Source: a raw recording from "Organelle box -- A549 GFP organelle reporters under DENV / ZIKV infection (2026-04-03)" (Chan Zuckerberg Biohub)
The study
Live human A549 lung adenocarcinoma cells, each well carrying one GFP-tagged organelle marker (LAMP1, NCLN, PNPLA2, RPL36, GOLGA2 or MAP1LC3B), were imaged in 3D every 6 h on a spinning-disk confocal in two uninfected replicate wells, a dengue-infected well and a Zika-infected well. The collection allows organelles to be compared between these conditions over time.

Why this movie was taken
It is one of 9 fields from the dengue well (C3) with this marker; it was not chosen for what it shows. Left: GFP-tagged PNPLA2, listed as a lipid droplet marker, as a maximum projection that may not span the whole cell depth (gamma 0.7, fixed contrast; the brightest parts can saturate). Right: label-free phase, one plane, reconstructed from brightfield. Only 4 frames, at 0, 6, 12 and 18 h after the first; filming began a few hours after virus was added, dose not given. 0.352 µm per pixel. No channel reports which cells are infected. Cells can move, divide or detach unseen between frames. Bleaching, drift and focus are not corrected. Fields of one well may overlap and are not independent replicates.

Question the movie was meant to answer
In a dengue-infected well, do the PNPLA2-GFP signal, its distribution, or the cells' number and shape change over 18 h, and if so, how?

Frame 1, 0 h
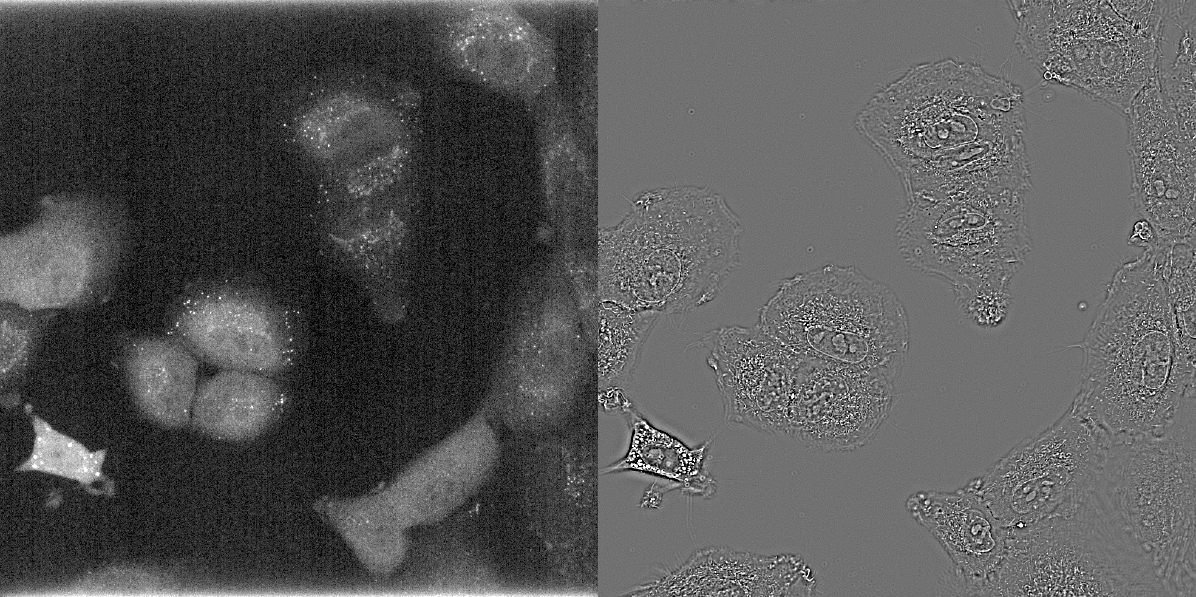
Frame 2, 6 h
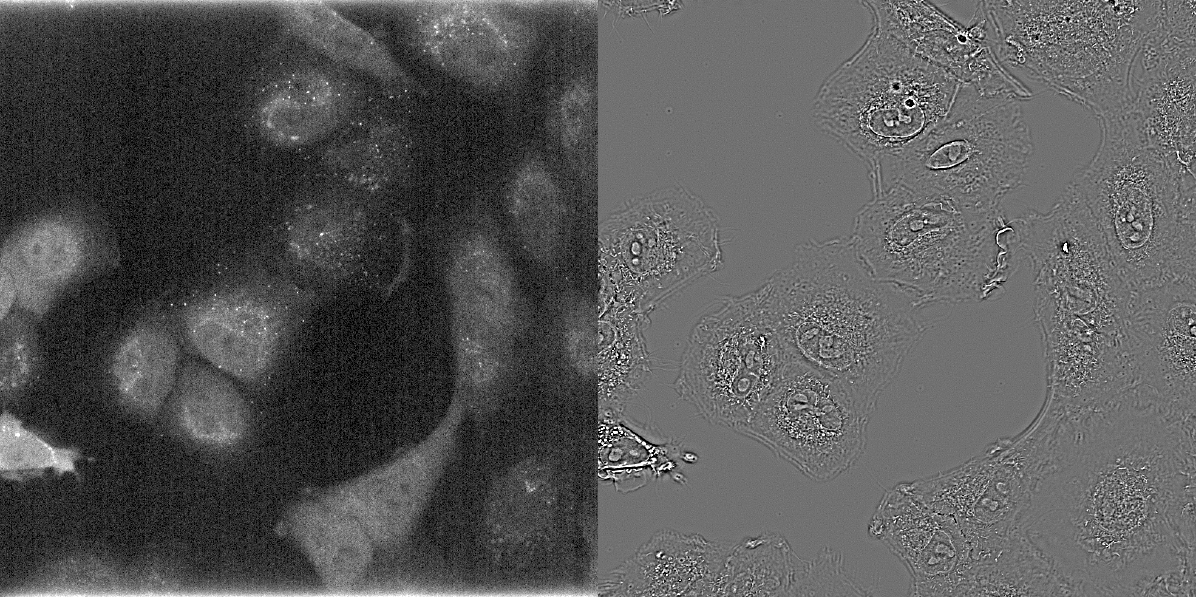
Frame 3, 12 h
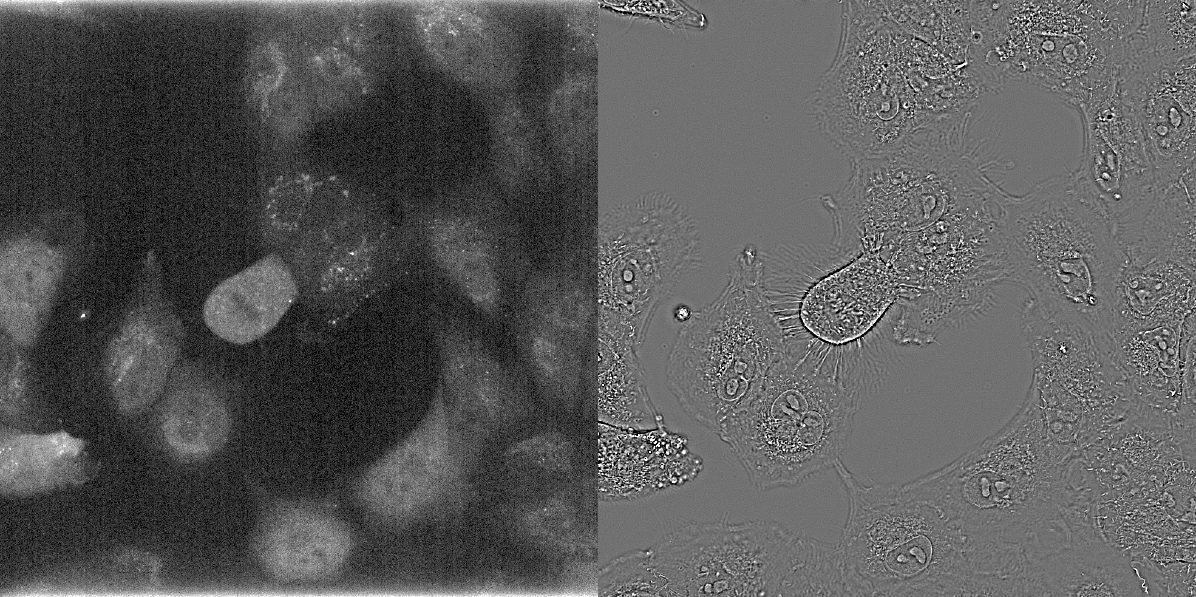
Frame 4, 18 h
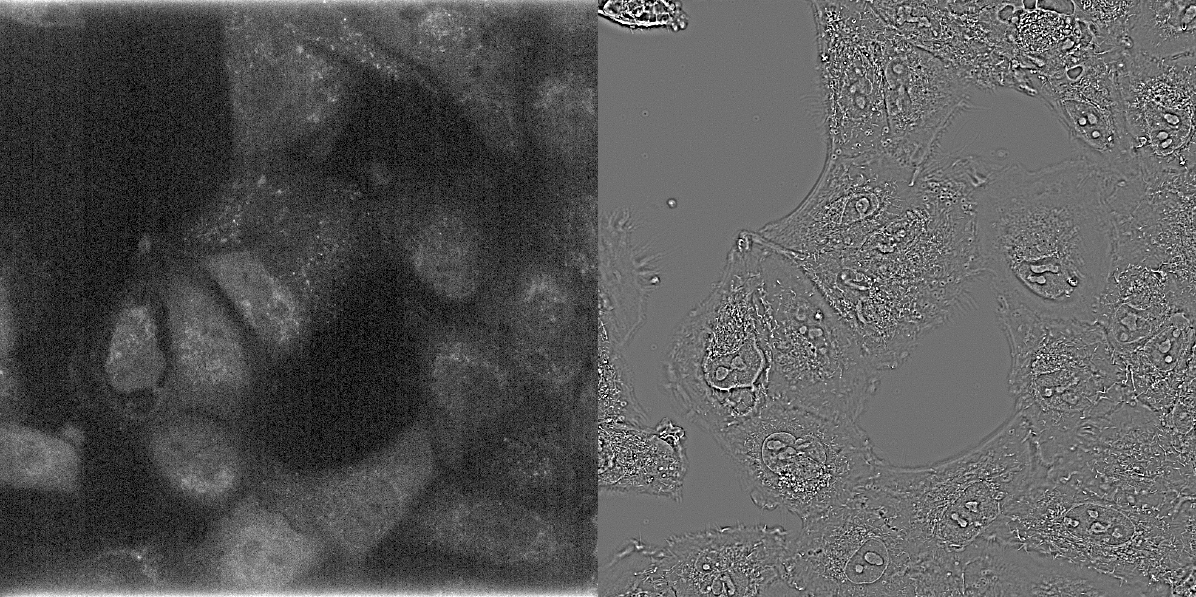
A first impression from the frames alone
A sharp-edged, nucleated PNPLA2-GFP territory with a dark cleft and a dark, rimmed round profile: cell-in-cell, vacuole or local retraction. Seen: at 12 h this cell is ordinary, with soft edges and a tapered process. At 18 h most of its PNPLA2-GFP sits in a compact body with an abrupt border. A dark cleft runs along the side facing the neighbour, a very dim apron surrounds the body, and a dark round area with a faint rim lies just below it. Phase shows a bold curved line around the nucleus. A small GFP remnant persists near the tip of the earlier process, so the apron may be this cell's own lamella. Inference: a live cell inside or on top of another (entosis-like) would give a cleft and two boundaries. The dark rimmed profile could instead be a large vacuole, because nuclei in nearby cells are not that much darker than their cytoplasm. A fold or one-sided retraction also fits. The change appeared in the same interval as the neighbour's probable division, when rounding and release could change tension on this cell, but a link is only a guess.

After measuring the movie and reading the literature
Compact cell body beside dark, vacuole-like pockets
Between 12 and 18 h one lung cancer cell in a dengue-exposed well came to show a compact, sharp-edged fluorescent body beside a dark round pocket, which could be a large vacuole or just a contracted cell body over a thin edge, and shows no sign of a second cell inside it.

The deciding tests (z-stack, membranes, DNA, fluid dye) could not be run, so the cause of this change stays open. The change itself is real, in one cell.

At 12 h the left cell of the original three-cell island is spread: soft-edged PNPLA2-GFP, a lobed or doubled nuclear outline and a tapered process with a small bright tip. At 18 h most of its GFP lies in a compact body of about 21 x 30 µm. The border drops from about 55 to about 23 linear units within 1.5-2 µm, and a bold phase line follows it. A dark cleft about 3.5 µm wide faces the neighbour, a dim apron surrounds the body, and an 8 µm dark, rimmed profile sits below.

The edge is sharp but not exceptional: 15th of 78 objects, below rounded cells, and rising since 0 h (0.43, 0.51, 0.57, 0.67). Domed bodies on flat lamellae occur in uninfected wells too. Core GFP fell (46 to 42), so the cytoplasm did not measurably condense.

Cell-in-cell is the weakest of the three main readings (about 10%). One nucleus is visible, inside the body. There is no crescent host nucleus, the body is not round and its left edge has no halo. The apron reaches the tip this cell already had and is as dim as its 12 h lamella. In published mitotic entosis the dividing cell or its daughter enters; here the probable divider's likely daughters lie outside.

Between the other two the evidence is close: a large vacuole beside the body (about 45%) or retraction over a thin lamella (about 37%). For a vacuole, one cell in DENV_6, same well, has a compact GFP body amid a foam of phase-rimmed, GFP-dark compartments at 18 h, with lumens at 23-31 against the target's pockets at 23-26. Against it, the target has a single rimmed pocket, its cleft is not visibly closed, and its GFP equals thin lamella. The GFP is a maximum projection, so a pocket looks dark only if almost no cytoplasm lies over or under it, and parts at different depths could appear side by side.

Counting fields with a clear counterpart: dengue 1 of 2 others, uninfected 0 of 2, Zika 0 of 1 with one uncertain profile. This unblinded count of two cells in one well shows no infection effect. Nearest in print is Zika-induced ER vacuolation, reviewed in PMC6971992, with dengue vacuolation of monocytes in PMC8121593. The record has no paper. Its archive's 3D phase and virtual nucleus and membrane channels are the next test: a closed lumen and one nucleus for the vacuole, no lumen for retraction, two membranes and two nuclei for cell-in-cell.

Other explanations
1. Retraction or steepening of the cell body over a thin lamella, no vacuole (about 37%).
For: domed bodies with bold nuclear-side phase rims on flat lamellae occur in uninfected and infected fields (U2_6 f3 168,193; Z1 f1 345,430; D6 f4 445,124). Apron continuous with the earlier lamella; the cleft is as dim as lamella; edge sharpening is gradual.
Against: does not by itself give the rimmed round profile. No rise in core GFP (46 to 42), though bleaching is uncorrected.

2. Cell-in-cell or entosis (about 10%).
For: sharp body, partial dark halo, a lobed or doubled nuclear outline at 12 h; mitosis-linked entry is known.
Against: no second nucleus or crescent host nucleus at 18 h, body not round, no halo on the left edge. The cell was attached and interphase at 12 h, and the likely daughters of the probable divider lie outside.

3. Overlap with the neighbour, or a fold (about 8%). Not excluded without z; the cleft separates the GFP bodies rather than overlapping them.

4. Imaging or display artefact. Gamma and contrast are ruled out as the cause, since the border is also in phase and nearby cells are normally sharp. The projection could flatten parts at different depths into one plane, and the phase is one plane only, so the apparent side-by-side layout may be partly a projection effect.

5. Dengue effect. Not testable here. Neighbour's division. Timing only, 1 event.

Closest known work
Nearest opened: PMC6971992 (passages read). Review stating that Zika-infected cells form extensive ER-derived vacuoles and die by a paraptosis-like route, citing Monel et al. 2017 (original not opened; a remembered id failed). Same: flavivirus, large vacuoles. Differs: Zika, many vacuoles, ER origin shown. Left as new: at most two cells in a dengue-exposed A549 well, infection unknown.

PMC8121593 (passages read). Dengue exposure vacuolates blood monocytes (82.5% versus 24% at 24 h). Differs: blood cells, fixed stain, TNF-linked.

PMC5505699 (passages read). Mitosis-driven entosis in adherent epithelium; the dividing cell or daughter enters. Here the changed cell is the neighbour.

PMC5624876 (passages read). Adherent entosis at 1.5-2%: round inner cell, crescent host nucleus; neither is visible here.

PMC10907354 (passages read). Review with the same criteria.

PMC11542918 (passages read). Giant single vacuoles in detached, actin-disrupted mammary cells; not in adherent cells.

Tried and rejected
- First edge measure missed the target at 18 h; replaced.
- First GFP budget used background boxes that fell on cells and is void; redone in a check.
- The 'D6 open bg' and 'D6 hole bg' readings landed on cells and are not used, so the DENV_6 lumens have no valid cell-free reference.
- Bold phase ridges do not separate conditions: 13 of 43 are in the two uninfected movies. The ridge U2_6 f1 (222,110) was not inspected.
- 'The round profile is a second nucleus': unlikely, since nuclei here keep most of the GFP (53 against 60 in this body; 61 against 67 at 12 h) and the profile is at 26. A dim host cell's nucleus is not strictly excluded.
- 'GFP condensed into the body': not supported (core mean 46 to 42).

